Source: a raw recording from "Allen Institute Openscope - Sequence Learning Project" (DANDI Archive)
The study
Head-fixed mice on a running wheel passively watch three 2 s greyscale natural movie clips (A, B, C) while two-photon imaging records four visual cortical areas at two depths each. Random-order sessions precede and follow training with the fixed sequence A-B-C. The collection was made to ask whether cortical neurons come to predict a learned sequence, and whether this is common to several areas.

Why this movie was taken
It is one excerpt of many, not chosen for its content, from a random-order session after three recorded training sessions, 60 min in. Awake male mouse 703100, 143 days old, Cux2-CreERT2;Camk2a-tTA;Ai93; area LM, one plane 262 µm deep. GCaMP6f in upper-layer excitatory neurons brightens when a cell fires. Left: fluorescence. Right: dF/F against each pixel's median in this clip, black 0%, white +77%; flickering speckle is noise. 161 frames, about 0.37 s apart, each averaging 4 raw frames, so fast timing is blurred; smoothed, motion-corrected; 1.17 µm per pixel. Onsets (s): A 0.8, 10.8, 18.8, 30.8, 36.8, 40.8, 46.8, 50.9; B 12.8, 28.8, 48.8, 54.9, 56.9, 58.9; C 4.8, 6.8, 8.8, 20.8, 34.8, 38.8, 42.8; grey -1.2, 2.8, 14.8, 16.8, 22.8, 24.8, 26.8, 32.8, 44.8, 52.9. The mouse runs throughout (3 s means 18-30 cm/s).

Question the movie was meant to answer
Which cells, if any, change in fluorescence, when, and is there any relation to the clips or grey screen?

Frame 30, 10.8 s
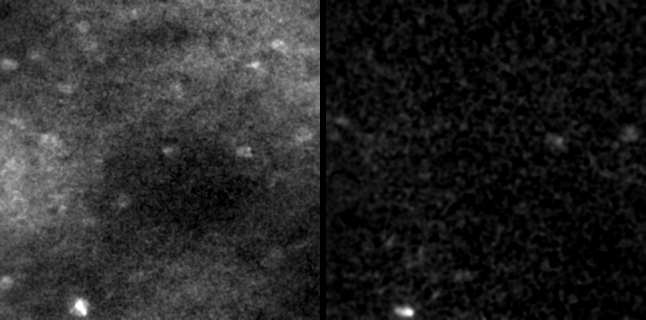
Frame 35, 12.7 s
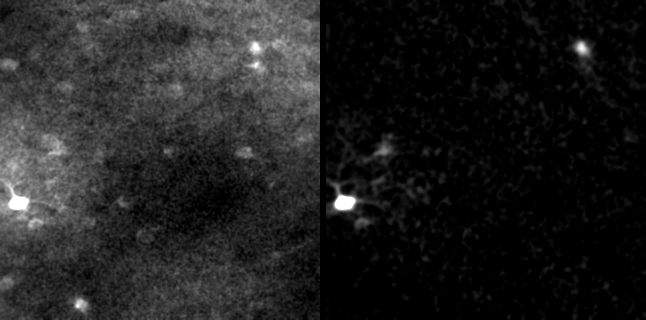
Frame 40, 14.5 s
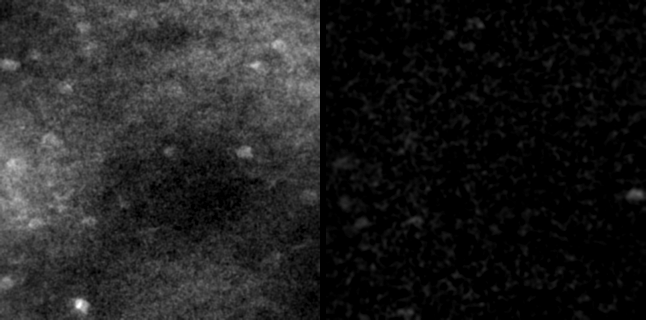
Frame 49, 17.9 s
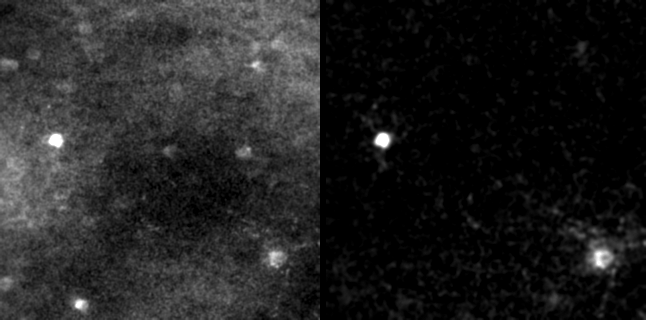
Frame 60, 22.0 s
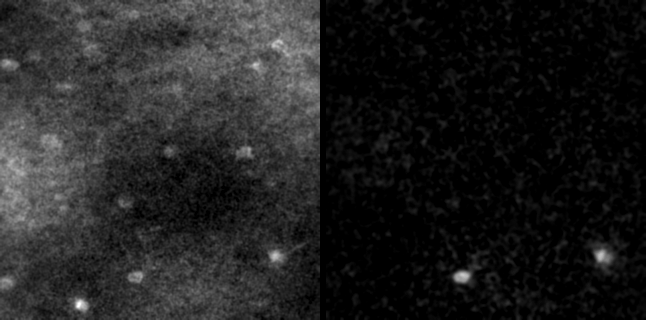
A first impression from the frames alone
A weak neuron answers all seven C clips at one fixed early phase, including three C in a row. Seen (notes): this soma rises about 13-20% at 0.5-0.8 s into every C and at no matching phase of A, B or grey. Amplitude does not collapse across the C-C-C run. Inference: clip identity at this depth may be carried by a low-gain, reliable cell while the conspicuous bursters are mostly not tied to clips. If the cell also resists adaptation, that would be unusual beside the fading haze.

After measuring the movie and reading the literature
A faint neuron answers one clip every time
In a mouse passively watching three short clips in random order, one dim visual-cortex neuron brightened about half a second into all 7 showings of clip C, by a similar amount even three times in a row, and in none of 22 other showings that could be scored in this minute.

What cannot be said comes first. The clip images, eye position, pupil, the rest of the session and any recording of this cell before training were not available. The visual cause is therefore inference and the effect of training untested. The evidence is one cell in one minute.

Within that limit the reader's observation is right. A small soma below a larger bursty neuron brightens in 7 of 7 clip C presentations and in 0 of 22 scored A, B or grey ones. It begins 0.3-0.4 s after onset and peaks at 0.5-0.9 s at 14-19%. Two tests deal with its having been picked by eye. A search over the field and all phases scores 10.6 here and never above 4.0 in 200 label shuffles. Leaving out each C in turn, the other six always choose the same spot and phase, and the held-out C responds.

The signal is the cell's own. The footprint is a separate soma, it stays silent through its neighbour's main burst, and it survives neuropil subtraction. A very small 3 px region weakens the separation. Motion is at most 0.3 px. Frame averaging blurs timing to about 0.37 s and can alter peak heights, but clip onsets fall at varied points within frames, so averaging cannot create a response confined to C. I measured the fluorescence panel, not the dF/F display. A one-minute excerpt could exaggerate the perfect score.

Three C in a row gave 7.4, 8.2 and 12.1%: no decline, in a single run. One common lag suffices, but identical amplitudes are mildly rejected (p 0.025), so 'constant' would be too strong.

The broader interpretation is only partly supported. In this plane the target is the only one of 41 soma-like spots with trial correlation above 0.8. But that is no rule for weak cells. Across six movies 11 spots pass 0.8, and nine peak at 20% or more. Reliability is unrelated or positively related to size. The two weak ones are both in LM of this mouse, which favours the reader slightly but is two spots. One LM movie from another mouse, in fixed order, has none of 51. Bright AM and V1 cells also respond through immediate repeats, so not adapting is not special. The small size may reflect partial focus over a bright background.

No paper on this dataset was found. The nearest opened, PMC8397750, describes sparse, precisely timed episodes in V1 cells during a repeated movie. What is left as new is only the instance: LM, short random-order clips, one triple repeat.

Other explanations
1) Neuropil or process of the large neuron: under 2%; survives subtraction, separate footprint, silent in that neuron's burst. 2) Motion, brightness, display or averaging artefact: under 1%; shifts at most 0.3 px, field-wide change about 1-2%. 3) Chance from picking one cell among many: under 1%; 200 field-wide shuffles and leave-one-out selection. 4) Running or arousal: about 3%; running at C 24-29 cm/s (from 3 s means, so coarse), pupil not available. 5) Stimulus-locked eye movement or pupil change acting on the cell: about 3%, untested. 6) Learned prediction of C: under 3%; responses start after C onset and follow grey, A or C; no B-C pair occurs, so the trained transition itself is untested. 7) As the reason for the small size, partial focus or a bright background raising baseline: about 40%; peaks 219-310 counts against 1,700-1,950 for four bright cells. 8) Strengthening by training: cannot tell.

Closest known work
PMC8397750 (opened, passages) is nearest: V1 L2/3 cells respond to a repeated natural movie in sparse episodes, precise in time, with gain unstable over weeks. Same: brief time-locked episode in single excitatory cells. Different: V1, GCaMP6s, 30 s clip. Left as new: only one LM cell with random-order 2 s clips, including one immediate triple repeat. PMC8397766 (opened, passages): skewed V1 reliability to natural movies, with drift. PMC7018721 (opened, passages): a few highly responsive V1 cells carry each natural image, which speaks against a weak-cell code. PMC10619982 (opened, passages): about 97% of V1 and AM-PM units movie-tuned, fields 0.02-20 s. PMC8856714 (opened, passages): same Cux2 line and LM, population differentiation. PMC7366664 (opened, passages): widefield natural-movie reliability slightly weaker in LM than V1. PMC10849505 (search abstract only): sequence learning in V1.

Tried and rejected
Rejected as causes: leak, motion, field-wide brightness, ROI size (4-7 px), chance selection. Rejected as a rule: 'weak cells are the reliable ones'. Reliability and peak size are not negatively related: Spearman 0.29 (p 0.07) here, 0.31 (p 0.012) in AM, and -0.04 to 0.12 in the other four movies. Nine of the 11 spots above 0.8 peak at 20% or more (8 at 56% or more); the 2 weak ones are both in LM of this mouse. Rejected as unusual: lack of adaptation. Two bright AM cells still respond throughout A-A-A (58, 71, 95 and 42, 57, 24%), and one V1 cell over three B-B pairs (43-31, 46-23, 43-45%), though with falls in several. Failed: matching the cell to the earlier session.

